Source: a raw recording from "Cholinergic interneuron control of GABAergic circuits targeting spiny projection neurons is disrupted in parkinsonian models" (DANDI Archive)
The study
Cholinergic interneurons release acetylcholine in the striatum, where it acts on GABAergic interneurons that regulate spiny projection neurons. The authors compare this circuit in healthy mice and mouse models of Parkinson's disease.

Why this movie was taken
It is one of many repeated trials, collected to compare electrically evoked acetylcholine release in control and Parkinson's-model mice; it was not chosen for what it shows. This is a Parkinson's-model mouse (male C57BL/6; keyword dopamine depletion; exact model and any drugs in the bath not given here), mouse 2, slice 1, field 5, trial 2: a live 280 µm sagittal slice under two-photon imaging at 920 nm. GRAB-ACh3.0 is a membrane sensor that brightens when it binds extracellular acetylcholine. Left: fluorescence, fixed contrast. Right: dF/F against the 3 s before the pulse, -20% (black) to +150% (white). The field is a disc 50 µm across; black corners and central dot are unscanned. 219 frames, about 51 ms apart, 0 to 11.2 s. One electrical pulse is logged at 4.95 s, from a bipolar electrode outside the field. Smoothing over 3 frames and in space blurs timing and fine detail; flicker is photon noise; motion and bleaching are uncorrected.

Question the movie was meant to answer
Does the sensor signal change around the electrical pulse, and if so when, where, by how much and for how long?

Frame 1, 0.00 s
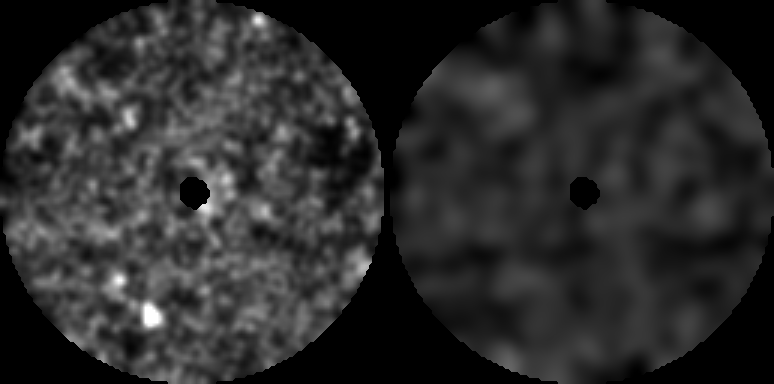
Striatal cholinergic interneurons are few, but their axons branch so densely that almost any patch of neuropil lies within micrometres of a release site. Many fire on their own in slices, and diffusion and acetylcholinesterase clear what they release, so resting acetylcholine reflects release balanced against removal. Acetylcholine excites several GABAergic interneuron types through nicotinic receptors, and these in turn inhibit spiny projection neurons; muscarinic receptors act on spiny neurons and restrain further release from the cholinergic terminals. Dopamine normally slows cholinergic firing through D2 receptors, so its loss in a Parkinson's model could alter release. The coming pulse should depolarise local axons directly, testing how much acetylcholine they can release and how fast the tissue clears it.

For now the tissue is at rest, nearly five seconds before the pulse. GRAB-ACh3.0 marks a fine-grained mesh of membranes, probably neuropil, while the dim pockets may be cell bodies, vessels or fibre bundles with little sensor. The few compact bright spots could be sensor aggregates or autofluorescent material. The sensor sits about 7% above its reference level on average, in the centre and at the edge alike, with weak patches that photon noise can explain. An excess shared by the whole field so soon after the laser starts fits unbleached sensor better than a local release. Because dF/F removes the baseline, a steady acetylcholine tone would not show.

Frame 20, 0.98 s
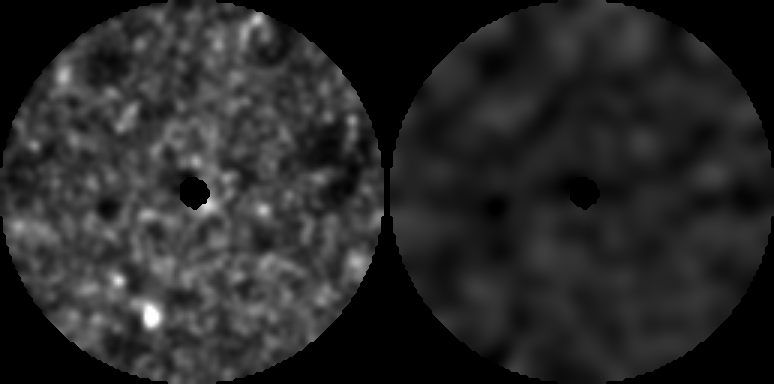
The striatal patch stays at rest, with no local release event that stands out from the noise, but its sensor light sinks as a whole. GRAB-ACh3.0 averages about 8% above its reference at 0.15-0.3 s and about 3% by 0.98 s, with no local source. A similar early fall, of about 4-10%, occurs in other recordings of this study, including one from a control mouse, so bleaching or the start of laser illumination is a likelier cause than falling acetylcholine tone. The faint brighter and darker patches mostly rearrange within about 150 ms. In other recordings of this study evoked signals take about 0.15-0.4 s to halve, so a sizeable local release should linger in one place longer than that; these patches look more like photon noise.

Cholinergic interneurons may still be firing, but any acetylcholine they release here is too little or too steady to register, and a slow change in tone could hide inside the drift. The brightest compact spot holds its place, which fits a sensor aggregate or autofluorescent material rather than an active release site. The smaller spots flicker no more than photon noise would make them, so their identity stays open.

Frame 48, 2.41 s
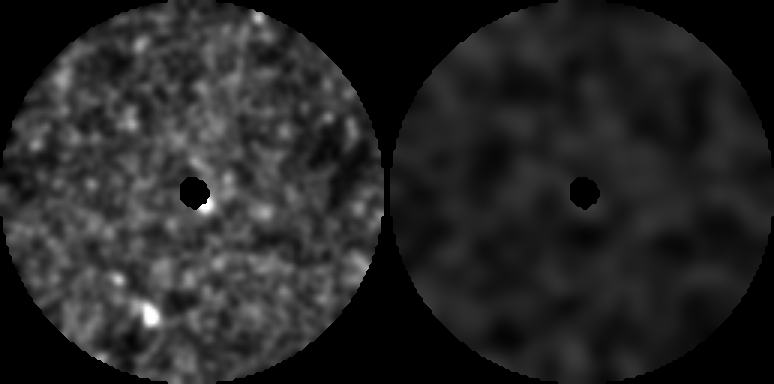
The striatal patch remains at rest, with no visible acetylcholine release between 0.98 and 2.41 s. GRAB-ACh3.0 drifts down slowly from about 3% above its reference to about zero over the whole field, more slowly than in the first second, and its faint patches change position from one sampled moment to the next without growing, spreading or fading in place as a local release should. From about 1.95 s the recording is inside the window that defines zero, so a near-zero average is partly built in from here on; the lack of a coherent rise within the field is the more useful evidence.

Cholinergic axons may still be releasing small amounts that diffusion and acetylcholinesterase remove before enough sensor is bound to rise above the noise. A silent local network would look the same, so this quiet says nothing specific about dopamine loss.

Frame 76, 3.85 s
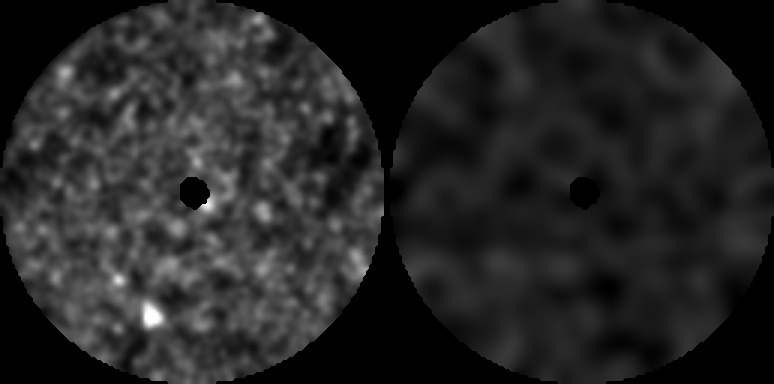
The striatal patch is still at rest about 1.1 s before the pulse, with no acetylcholine release that stands out from the noise. The strongest candidate is a faint GRAB-ACh3.0 rise beside the centre of the field at 2.88 s, but it is absent at 2.67 s and gone by 3.13 s. It is only slightly brighter than patches elsewhere, so photon noise is the likelier explanation, although a very small, quickly cleared release cannot be excluded.

The sensor-bearing neuropil and the dim pockets within it keep their positions, so the tissue is not visibly drifting or swelling. That gives the evoked response a stable reference: a rise shared across the neuropil after the pulse would be hard to blame on movement. Ongoing cholinergic firing could still be holding a steady acetylcholine tone, which this baseline would hide.

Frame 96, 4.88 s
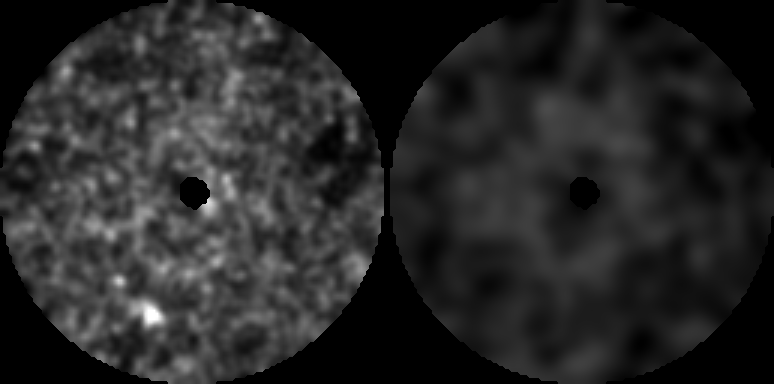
Up to 4.73 s the striatal patch stays at rest, its GRAB-ACh3.0 patches still rearranging like photon noise. At 4.88 s the sensor is slightly brighter across a broad central area, roughly 10-20% above baseline, while much of the edge stays near or below zero. This is wider and more coherent than the earlier patches, but still weak and seen at only one sampled moment.

The pulse is logged about 70 ms later, so evoked acetylcholine cannot truly precede it. The three-frame smoothing, however, probably mixes in the next frame, which may already contain the first sensor response after axons are depolarised. If so, the central pattern need not mark a release hotspot, since different parts of the disc are scanned at different times within a frame. Spontaneous release or noise could look the same. A strong rise next would favour early evoked release; a return to baseline would favour noise.

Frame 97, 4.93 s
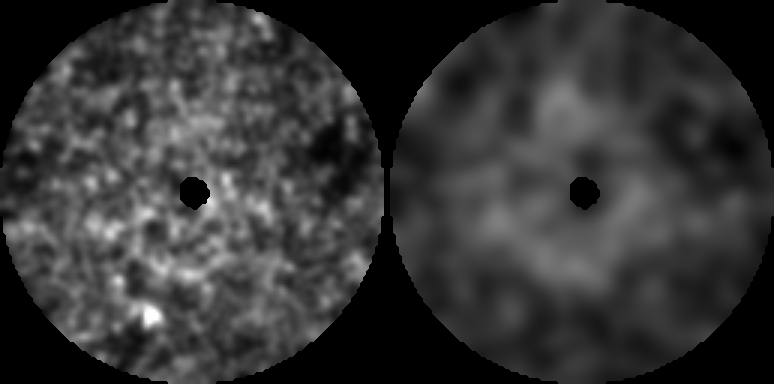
The striatal patch now appears to be entering its evoked acetylcholine response. GRAB-ACh3.0 has more than tripled its central rise in one frame: the central neuropil is about 25-45% above baseline, from roughly 10% at 4.88 s, while the edge has reached only about 10%. The raw fluorescence brightens on the same fixed mesh, which fits acetylcholine binding rather than tissue movement. The continued rise weakens the noise explanation offered earlier and favours early evoked release.

The pulse probably fired cholinergic axons, and calcium entry then released vesicles within milliseconds; the sensor's own binding is slower. The label precedes the logged pulse by about 20 ms, but a frame lasts 51 ms, so if the label marks its start the pulse falls inside this frame. Allowing for the smoothing, the first real rise belongs to this frame and the weak one at 4.88 s is its shadow. Other fields, from this mouse and others, brighten in the same frames and also centre first, so release is tied to the pulse and the centre-to-edge difference is probably scan order. A dim pocket near the edge stays close to baseline.

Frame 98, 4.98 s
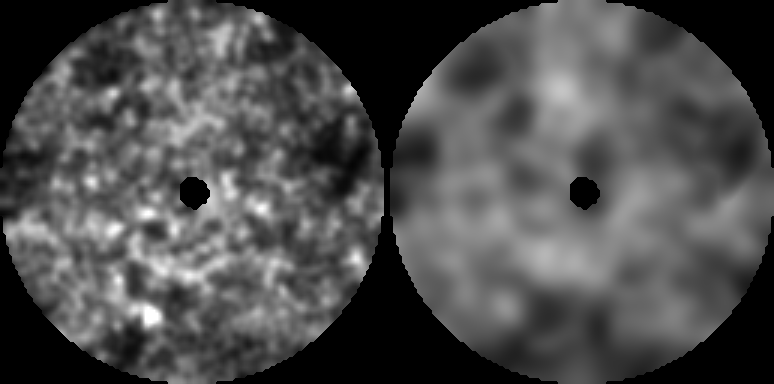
The striatal patch is now in a clear evoked acetylcholine response. GRAB-ACh3.0 has climbed from about 20% to nearly 50% above baseline averaged over the field, with the middle half of the neuropil at roughly 30-65% and small patches near 90-100%, and the label is now past the logged pulse. Three successive rises make noise very unlikely, and spontaneous release would have to coincide with the pulse.

The edge is catching up, at about 40% against about 60% in the centre, which weakens the case for a central hotspot and fits scan order plus release from many cholinergic axons at once. The rise probably reflects sensor binding, and perhaps local diffusion, catching up with release that took only milliseconds.

Several pockets respond weakly, and the larger ones near the edge match areas of dim sensor, probably cell bodies, vessels or fibre bundles; little sensor there could hide acetylcholine that is present. The brightest compact spot also lies in a weakly responding area. That supports an aggregate or autofluorescence, because steady light of that kind would itself dilute the change measured around it.

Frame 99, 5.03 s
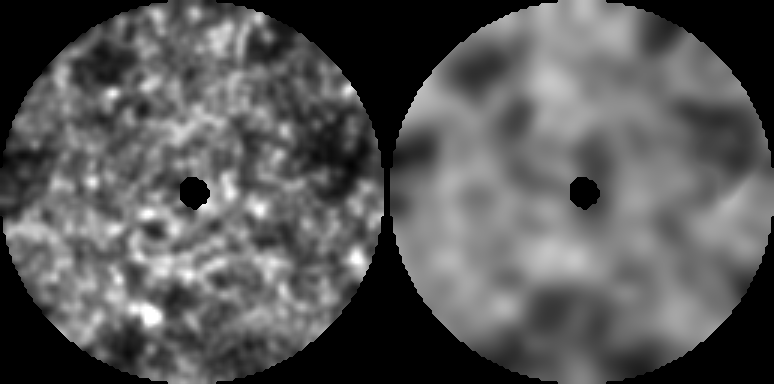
The sensor is still gaining acetylcholine signal, but the rise is slowing, so the patch is probably nearing its peak. GRAB-ACh3.0 now averages about 60% above baseline, with the middle half of the neuropil at roughly 45-75%, up from about 30-65%, and a few patches near 100%. The smaller step suggests that most vesicle release is already over and that the sensor is nearing balance with the local acetylcholine. Smoothing over three frames spreads even an abrupt rise across several labels, so the true climb is probably steeper than it looks.

The gain is shared across centre and edge, with no front moving through the field, which fits many cholinergic terminals firing together. The low-response pockets largely stay put, as expected for structures with little sensor. The sharp boundary beside the pocket near the edge is probably a scan seam, not a tissue barrier. Clearance by acetylcholinesterase and diffusion has presumably begun, but no decline is visible yet.

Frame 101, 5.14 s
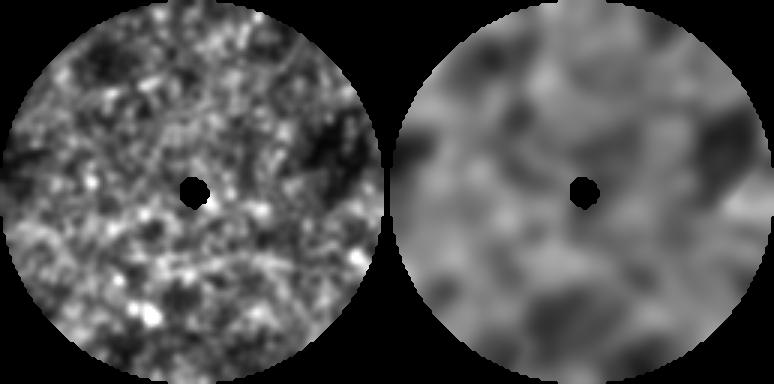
The striatal patch has passed its peak, and acetylcholine clearance is probably beginning to outpace new release. GRAB-ACh3.0 changes little at 5.09 s, averaging just under 60%, then eases to about 53% by 5.14 s, with the middle half of the neuropil at roughly 40-65%. That puts the peak roughly 100 ms after the pulse, with smoothing limiting the precision. Acetylcholinesterase and diffusion are probably lowering free acetylcholine, and the sensor's signal should lag that fall because it must first let go of what it has bound.

The decline is clearest around and above the centre, while the neuropil beside the large edge pocket remains near 100%. This contrast could reflect uneven release or clearance, but noise and the scan seam there make either hard to claim. Bleaching is an unlikely cause of the fall, because the slow loss just before the pulse, about 1% per second, is far too gradual. One small decline is still provisional; a continued fall would confirm it.

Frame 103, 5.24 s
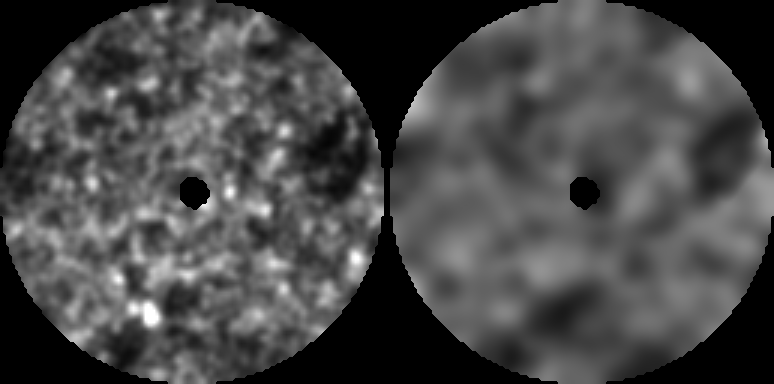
The striatal patch is now clearly clearing acetylcholine, confirming the provisional decline. GRAB-ACh3.0 has fallen through 5.19 s to about 40% above baseline on average, with the middle half of the neuropil at roughly 30-50%, from about 53% at 5.14 s. Terminals are probably releasing little more, while acetylcholinesterase breaks down what remains and diffusion dilutes it. Because bound sensor takes time to unbind, the free transmitter is probably lower than this signal suggests, though by how much the movie cannot show.

The fall is shared across centre and edge, with no front moving inward, as expected if removal acts throughout the neuropil. The tissue beside the large edge pocket has also dropped, from near 100% to roughly 60%, so most of its excess has gone. A small patch at the opposite rim stays at about 90%, but the sensor there is dim and the edge sparsely sampled, so prolonged release is uncertain. The low-response pockets remain, now with less contrast because the surrounding neuropil is dimming.

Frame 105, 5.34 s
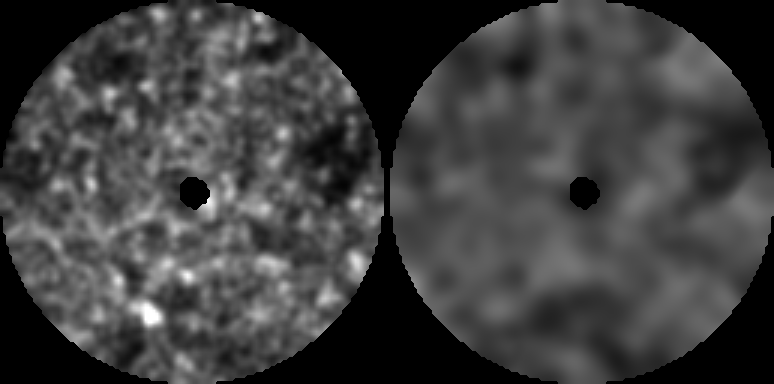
The striatal patch keeps clearing acetylcholine, and the evoked response has now lost half its peak. GRAB-ACh3.0 has slipped through 5.29 s to about 30% above baseline on average, with the middle half of the neuropil at roughly 20-40%, from about 40% at 5.24 s and 60% at the peak. The half-fall took about 0.3 s. Another field in this same slice falls by half faster, with a fitted half-time near 0.16 s, so sensor unbinding alone probably does not set the pace here, if conditions were the same. Slower clearance or some continued release could add to it. In other striatal slices, inhibiting acetylcholinesterase lengthens this sensor's response to a single pulse [PMC13449880], so the decay does carry information about clearance, blurred by the sensor. Nicotinic receptors on the GABAergic interneurons may therefore see a briefer pulse than the sensor shows.

The bright patch at the rim has dropped from about 90% to about 45%, which argues against prolonged release there. The neuropil beside the large edge pocket is fading more slowly and still reads about 50%, well above its surroundings. No area shows a clear renewed rise, so a second wave of release is not evident.

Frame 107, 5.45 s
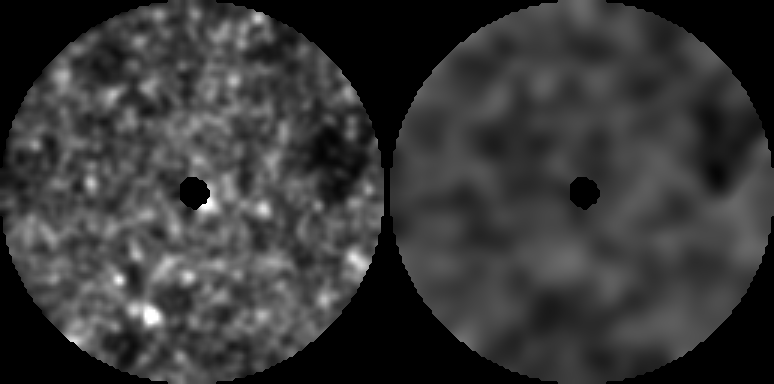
The striatal patch is still returning toward rest half a second after the pulse, and the return is slowing as it nears baseline. GRAB-ACh3.0 has eased through 5.39 s to about 21% above baseline on average, with the middle half of the neuropil at roughly 15-30%, from about 30%. The absolute fall is a little smaller than in the preceding tenths of a second, as expected of an exponential decay with no large new release.

The neuropil beside the large edge pocket still reads about 45%, twice the field average, so its excess is outlasting the general decay. Slower local clearance could do this, but the patch is small, dimmer than most neuropil and next to the scan seam, so the cause is unsure. The pocket itself reads near or slightly below zero, but with so little sensor there, noise can explain that.

What follows may be informative: a dip below baseline would suggest that ongoing cholinergic firing paused and resting tone fell, perhaps through muscarinic feedback or residual dopamine acting on D2 receptors. No such broad dip is visible yet.

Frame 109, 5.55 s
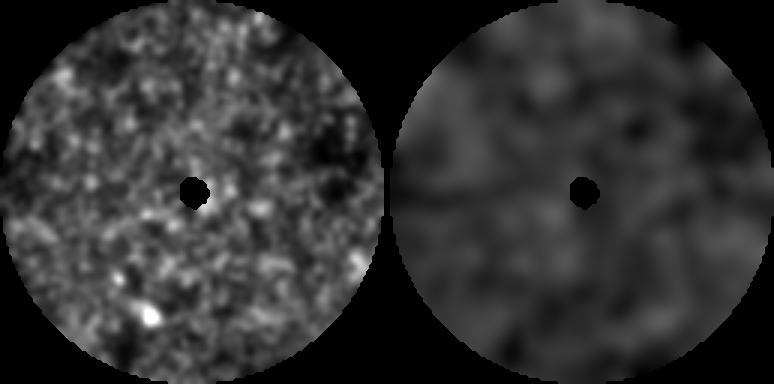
The striatal patch is now most of the way back to rest, about 0.6 s after the pulse, with no sign of renewed acetylcholine release. GRAB-ACh3.0 has eased through 5.50 s to about 14% above baseline on average, with the middle half of the neuropil at roughly 10-20%, from about 21% at 5.45 s. The response halved in about 0.3 s and has now fallen to roughly a quarter of its peak 0.5 s after it. This fits a single, roughly exponential decay with a half-time near 0.24 s. Acetylcholine clearance and sensor unbinding acting together could look like this, so the shape alone does not separate them.

The neuropil beside the large edge pocket has dropped from about 45% to about 12%, so its local excess is over and the pocket stands out less. Small patches near or below zero, including one between the centre and this pocket, are no larger than photon noise. They are not the broad dip that would suggest a pause in cholinergic firing, though the remaining decay could still mask a small one.

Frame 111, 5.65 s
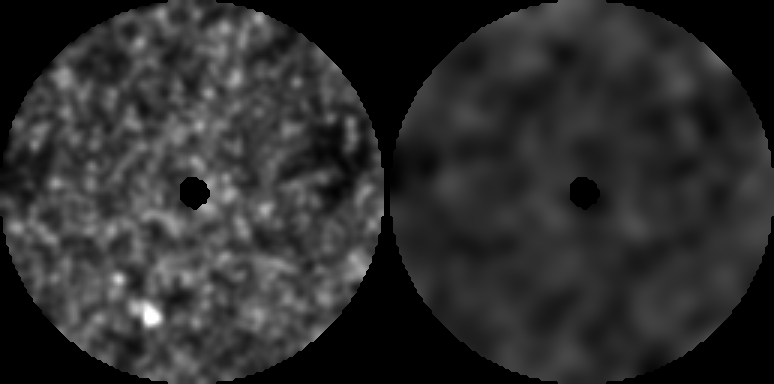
The striatal patch is close to rest about 0.7 s after the pulse, with the last of the evoked acetylcholine signal still fading. GRAB-ACh3.0 has slipped through 5.60 s to about 9% above baseline on average, with the middle half of the neuropil at roughly 5-15%, from about 14% at 5.55 s. A single exponential with a half-time near 0.24 s follows the fall to within about 1%, so one decay still accounts for the signal. There is no need to invoke slow residual release or a second wave.

A broad, slightly brighter area toward the rim opposite the large edge pocket has broken up, while a small area at that rim reads below zero. The sensor is dim there, so noise in a low baseline is more likely than a local loss of acetylcholine tone. Elsewhere the neuropil has not dropped below baseline, so a pause in cholinergic firing is not evident. As the remaining decay shrinks, it will hide less of any later dip.

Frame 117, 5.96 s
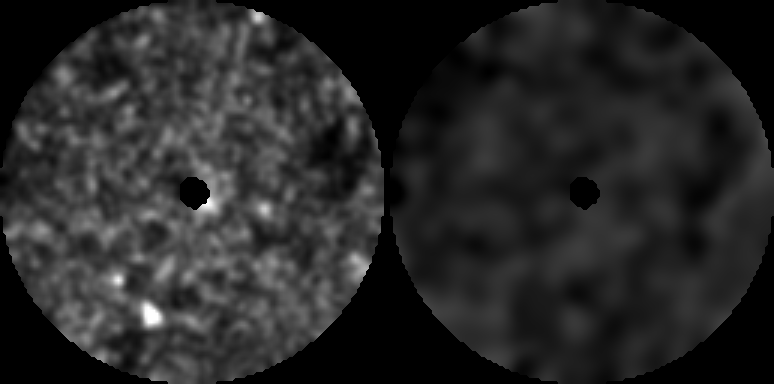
The striatal patch has almost finished returning to rest about 1 s after the pulse, and the evoked acetylcholine signal now barely rises above the noise. GRAB-ACh3.0 has settled to about 2% above baseline on average, with most of the neuropil within several percent of zero, from about 9% at 5.65 s. Allowing for a slow fall in the baseline, the half-time of about a quarter of a second predicts a similar remainder, so one release followed by a single decay still suffices.

A small spot between the centre and the rim opposite the large edge pocket brightens from 5.81 to 5.91 s, then fades by 5.96 s. Three-frame smoothing can stretch one noisy frame to about that length, so it is not good evidence of renewed release. Part of the nearby rim reads slightly below zero over the last few frames, but most of the neuropil does not follow. A field-wide fall in acetylcholine tone, as a strong pause in cholinergic firing might cause, is therefore not evident, though a small one could be hidden.

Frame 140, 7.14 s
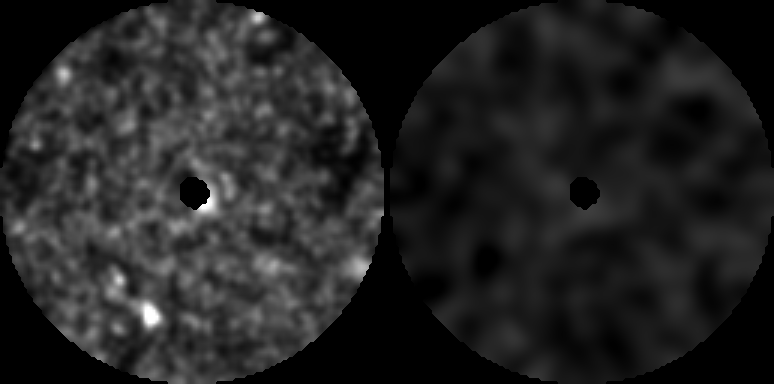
The striatal patch has returned to rest, and the evoked acetylcholine response is over within the limits of the noise. GRAB-ACh3.0 holds about 2% above baseline until roughly 6.3 s and reaches zero by about 6.5-6.7 s, some 1.5-1.8 s after the pulse. By 7.14 s it averages about 2-3% below baseline. With a half-time of a quarter of a second, less than 1% of the peak should now remain, so no substantial lingering release is needed. Acetylcholinesterase and diffusion have probably brought free acetylcholine back near its pre-pulse level.

The decay no longer hides much, so the test for a cholinergic pause is cleaner. The small shortfall is shared across the field and about what the slow fall before the pulse would give if it continued, so continued bleaching explains it without a pause. Deeper patches below zero shift from one sampled moment to the next, so a large fall in tone is not evident. Weak resting tone would also leave little to lose, so cholinergic neurons could pause without a visible dip.

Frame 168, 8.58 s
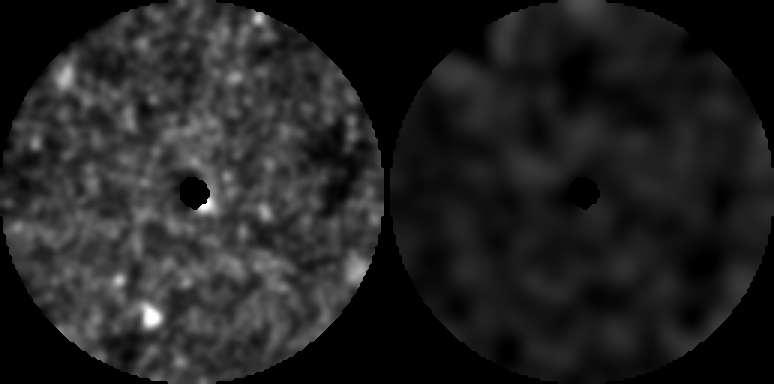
The striatal patch remains at rest from 2.2 to 3.6 s after the pulse, with no second wave of acetylcholine release and no sharp dip. GRAB-ACh3.0 averages about 2-4% below baseline across the whole field, and its faint patches rearrange from one sampled moment to the next. Other recordings of this study, including the control, sit a similar few percent low after the response, so slow bleaching is a likelier reason than reduced acetylcholine tone. At 8.58 s one stretch of rim reads slightly high while a strip beside it reads low; both are absent at 8.32 s, so noise in the sparsely sampled edge is the likelier explanation.

The single pulse has therefore left no lasting change in acetylcholine tone that this recording can detect. In other work, pauses in cholinergic firing last from about 200 ms to a second [PMC8878708], so a large one should already have shown if resting tone were high enough. The sensor-bearing mesh and the brightest compact spot hold their places, which makes a focus shift an unlikely cause of the return to baseline.

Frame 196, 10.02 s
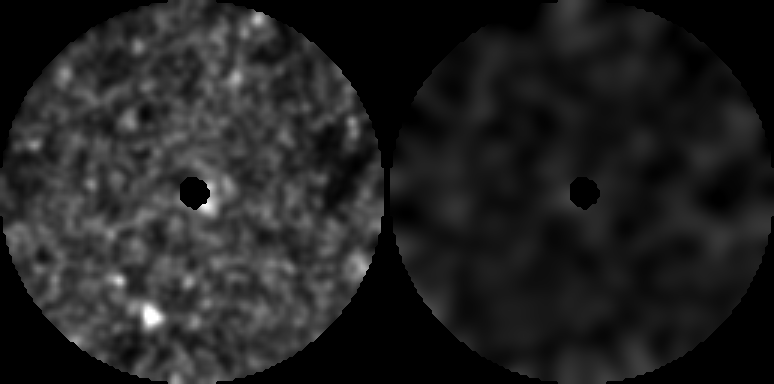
The striatal patch stays at rest from 3.6 to 5.1 s after the pulse, with no delayed acetylcholine release and no sharp dip. GRAB-ACh3.0 averages about 3-4% below baseline across the field. The offset grows slowly, in keeping with the drift before the pulse, so continued bleaching is the simplest explanation, though a slightly lower tone cannot be excluded.

The low spot at the large edge pocket at 10.02 s was not there at 9.56 s. With so little sensor in the pocket, noise fits better than local acetylcholine loss. A small rim patch about a quarter turn from the pocket reads slightly high in several samples, so chance noise in one frame is not enough to explain it. A small baseline error at the poorly sampled edge is likelier than continuing release.

Recovery of the signal shows that the evoked acetylcholine was cleared, but not that the terminals have refilled their vesicles; only a second pulse could test that.

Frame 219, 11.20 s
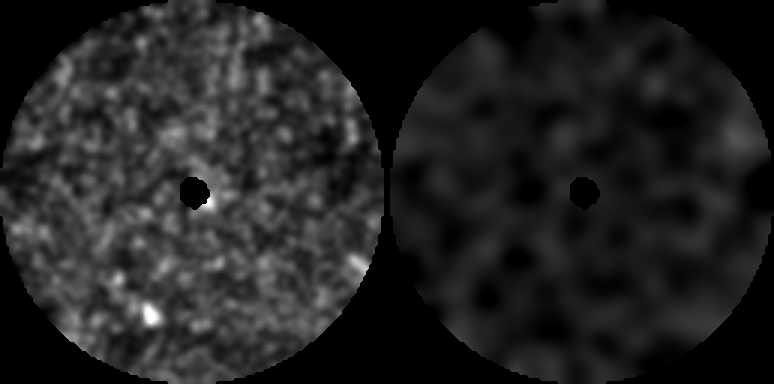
The striatal patch stays at rest to the end of the recording, 6.25 s after the pulse, with no delayed acetylcholine release and no sharp dip. GRAB-ACh3.0 averages about 4% below baseline, probably through slow bleaching. Its patches look grainier at 11.20 s, including a brighter one near the large edge pocket, but none lasts between sampled moments. The final frame has no later neighbour to smooth with, so noise explains this better than renewed release.

Overall, the pulse evoked one field-wide acetylcholine transient: about 60% on average at its peak roughly 100 ms later, halved about 0.3 s after that and gone within about 1.5-1.8 s of the pulse. Many cholinergic terminals probably released together, and enzymatic breakdown and diffusion then cleared the transmitter, with sensor unbinding blurring the visible decay. These terminals can therefore still release acetylcholine in this Parkinson's-model slice, but only comparison with control trials could show whether dopamine loss alters its amount or clearance.

